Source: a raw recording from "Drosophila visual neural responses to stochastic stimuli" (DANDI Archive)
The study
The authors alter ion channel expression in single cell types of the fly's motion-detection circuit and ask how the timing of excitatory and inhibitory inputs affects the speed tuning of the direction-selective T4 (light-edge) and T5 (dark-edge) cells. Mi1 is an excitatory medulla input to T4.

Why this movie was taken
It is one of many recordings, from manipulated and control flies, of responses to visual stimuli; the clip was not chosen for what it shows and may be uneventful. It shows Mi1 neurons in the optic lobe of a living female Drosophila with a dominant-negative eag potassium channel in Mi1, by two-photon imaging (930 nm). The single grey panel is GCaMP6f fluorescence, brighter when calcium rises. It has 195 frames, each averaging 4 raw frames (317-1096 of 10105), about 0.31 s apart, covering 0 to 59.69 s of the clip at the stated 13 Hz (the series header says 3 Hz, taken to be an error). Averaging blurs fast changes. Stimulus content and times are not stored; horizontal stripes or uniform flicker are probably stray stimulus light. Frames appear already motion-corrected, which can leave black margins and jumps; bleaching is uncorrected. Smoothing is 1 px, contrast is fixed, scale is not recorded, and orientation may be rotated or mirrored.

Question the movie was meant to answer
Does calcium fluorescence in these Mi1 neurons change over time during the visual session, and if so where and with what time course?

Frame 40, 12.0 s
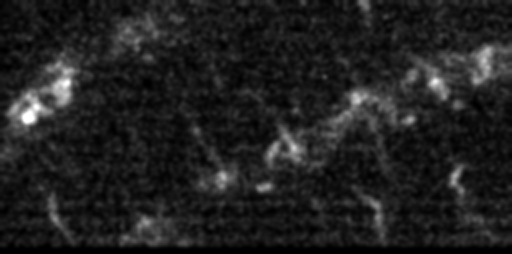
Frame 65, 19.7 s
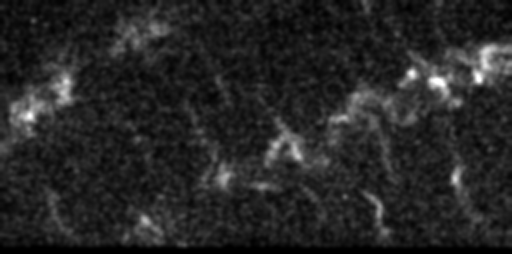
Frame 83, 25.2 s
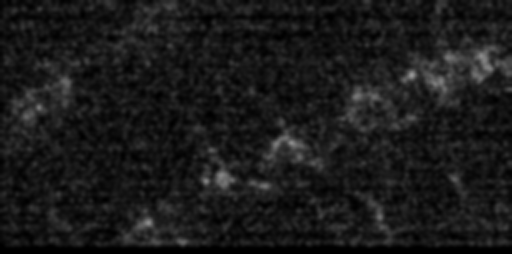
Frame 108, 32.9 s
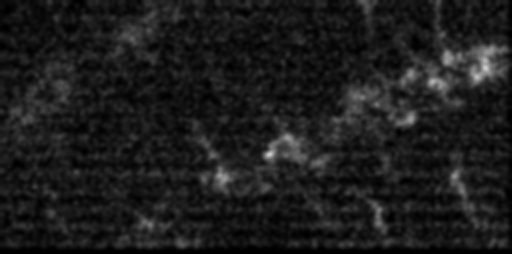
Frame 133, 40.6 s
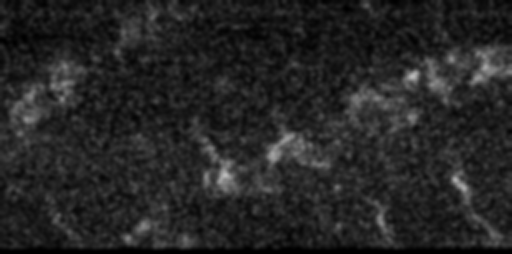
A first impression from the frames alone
Calcium may travel across columns during each striped-light epoch: far end first, then arched arbor, then sometimes a weak edge-cluster recovery. Seen: striped light returns about every 10 s (near 12, 22, 32, 42 and 52 s). The far end is high soon after stripe onset (22.2, 32.9, 42.5-42.8, 52.6 s). The arched arbor stands out later (33.8-35.7, 44.3, 53.8-54.5 s) while the far end is fading. The edge cluster is low early in the epoch and partly recovers later (15.4, 44.3, 54.5 s). The notes treat these as separate local responses and do not describe a sequence. Established: Mi1 cells are columnar and retinotopic. Inference: a slowly moving or sequentially presented pattern may cross neighbouring columns, so the tissue would map stimulus position into time. Stimulus-locked tissue motion or different response durations could imitate a sequence, and the edge cluster also rises at 44.3 s together with the arched arbor, which weakens a simple wave.

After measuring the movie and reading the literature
One patch leads, but no calcium wave shown
In one fly, during four of five pauses in visual flicker, one patch of a visual neuron type was active earlier than its neighbours, but the delay varied fivefold and the same order was not seen clearly in other flies, so a travelling wave or moving pattern is not shown.

The claim is that calcium moves along the Mi1 band in each striped-light epoch. The tests it most needs, alignment to the stimulus file, unaveraged frames and receptive fields, could not be run, and the event-to-event test came out against it.

What is seen: in 4 of 5 striped epochs of one movie, the far end leads the arched arbor by 0.20-0.28 s in centre of mass, also after correcting for lateral shift and slow structural drift. The fifth epoch follows darkness and is a shared onset response with the opposite sign. Flicker epochs show the opposite small difference.

Some evidence favours a wider order. If the first 0.6 s is dropped, mean timing is graded from far end to edge cluster, and 30 of 55 region pairs agree in all four epochs. A flat trace would fall in the middle of this range, so the gradient is mainly an early far end and a slightly late edge. With the whole epoch the arch is last and the gradient is lost.

Other evidence is against travel. Peak delays range from 0.6 to 3.1 s; the next arbor peaks with the arch; the edge has no repeatable peak. Timing follows position in two epochs and hardly in two. The far-to-arch lag asymmetry is as large between different epochs as within one, so average time courses differ but no event is shown passing between patches.

The background suggests what the stripes are. Their stray light is steady and at the midpoint of full bright and full dark, with a period near 181 Hz. I infer a uniform grey interleave; a constant-mean pattern is not excluded. In this movie correlation between regions falls from 0.73 to 0.36, more than noise explains. That fall occurs in 3 of 4 eagDN movies but not in the same fly's second movie, and local fluctuation across clusters is larger in stripe epochs only in 15982658. I therefore make no general claim.

Among the other eagDN movies, 1 of 5 bands has an order consistent with position. The two controls show no detectable stripe epochs, so the channel manipulation is untested as a cause.

Four-frame averaging cannot create second-long leads, but one plane and four epochs, with regions chosen after viewing, leave room for chance. The nearest paper opened, PMC13211874, images Mi1 and takes baselines from grey interleaves without reporting such an order in the passages read. The source paper could not be opened. What remains is a modest lead on patch-specific timing.

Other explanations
(1) A pattern moving across or visiting columns (first reader's reading), 0.2. For: far first in 4 of 4 epochs after the dark-to-stripe one; graded mean order once the first 0.6 s is dropped. Against: variable delays, arch and next arbor together, mixed rho, matched epochs no better than mismatched, grey-level background.
(2) Carry-over from flicker with different decay by patch; a likely contributor to the main explanation. For: far is elevated before epochs 2 and 4 (1.38, 1.35); order consistency in two replicate movies falls when early frames are dropped (0.51 to 0.06, 0.60 to 0.04). Against as a full account: here the far-arch difference survives dropping 0.6-0.9 s (+0.17, +0.12 s).
(3) Intrinsic spread between columns, 0.04. Against: zero-lag dominance and no event pairing.
(4) Tissue motion, 0.04. Lateral shifts at most 3 px and uncorrelated. An axial/pattern proxy drifts slowly (-0.20 to +0.22 over the minute), barely changes within stripe epochs, and regression leaves the order. It is only a proxy; true depth was not measured.
(5) Stripe light leaking into regions: background was subtracted by row and local blobs are visible; unlikely.
(6) Chance from four epochs and regions chosen after viewing remains possible.

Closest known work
PMC13211874 (opened, passages read) is the nearest: Mi1 GCaMP6f two-photon imaging, a light-onset peak falling to a plateau, receptive fields from ternary noise bars, and baselines taken from grey interleaves. Same: cell type, indicator, transient response to light, grey interleaves. Differs: C2 silencing; no order or desynchronisation across columns in the passages read. What is left as new is only the patch-specific timing in striped epochs, in one movie.
PMC10882054 (not opened): heterogeneous wiring of Tm9 across columns, a loose analogue. PMC5435463 (not opened): T4 input connectome, context only. PMC9474608: could not be opened.
The searches were few and returned little on Mi1 physiology, so absence from print is weakly supported.

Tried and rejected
Fixed-speed propagation (delays vary fivefold). Event transfer from far to arch (matched and mismatched epochs equal). Frozen repeated response (detrended repeatability 0.16). Lateral motion and slow structural drift as the cause. Noise as the cause of lower synchrony (split-half reliability 0.82-1.00). A general claim that stripe epochs desynchronise or enlarge local activity: withdrawn, as 1 of 4 and 2 of 4 movies go against it. Cluster order in replicates looked repeatable but in 15983323 and 15983320 faded when early frames were dropped; in 15982658 it stayed weak (0.19 to 0.31), and here 0.46-0.67 remained without detrending. A first motion script failed and was rewritten.
Raw data handling: averaging four frames (0.31 s) blurs fast events and could hide a rapid sequence, but cannot create second-long leads. A single optical plane and a 60 s excerpt leave four usable epochs and could make a chance order look regular. Stored motion correction does not correct depth.

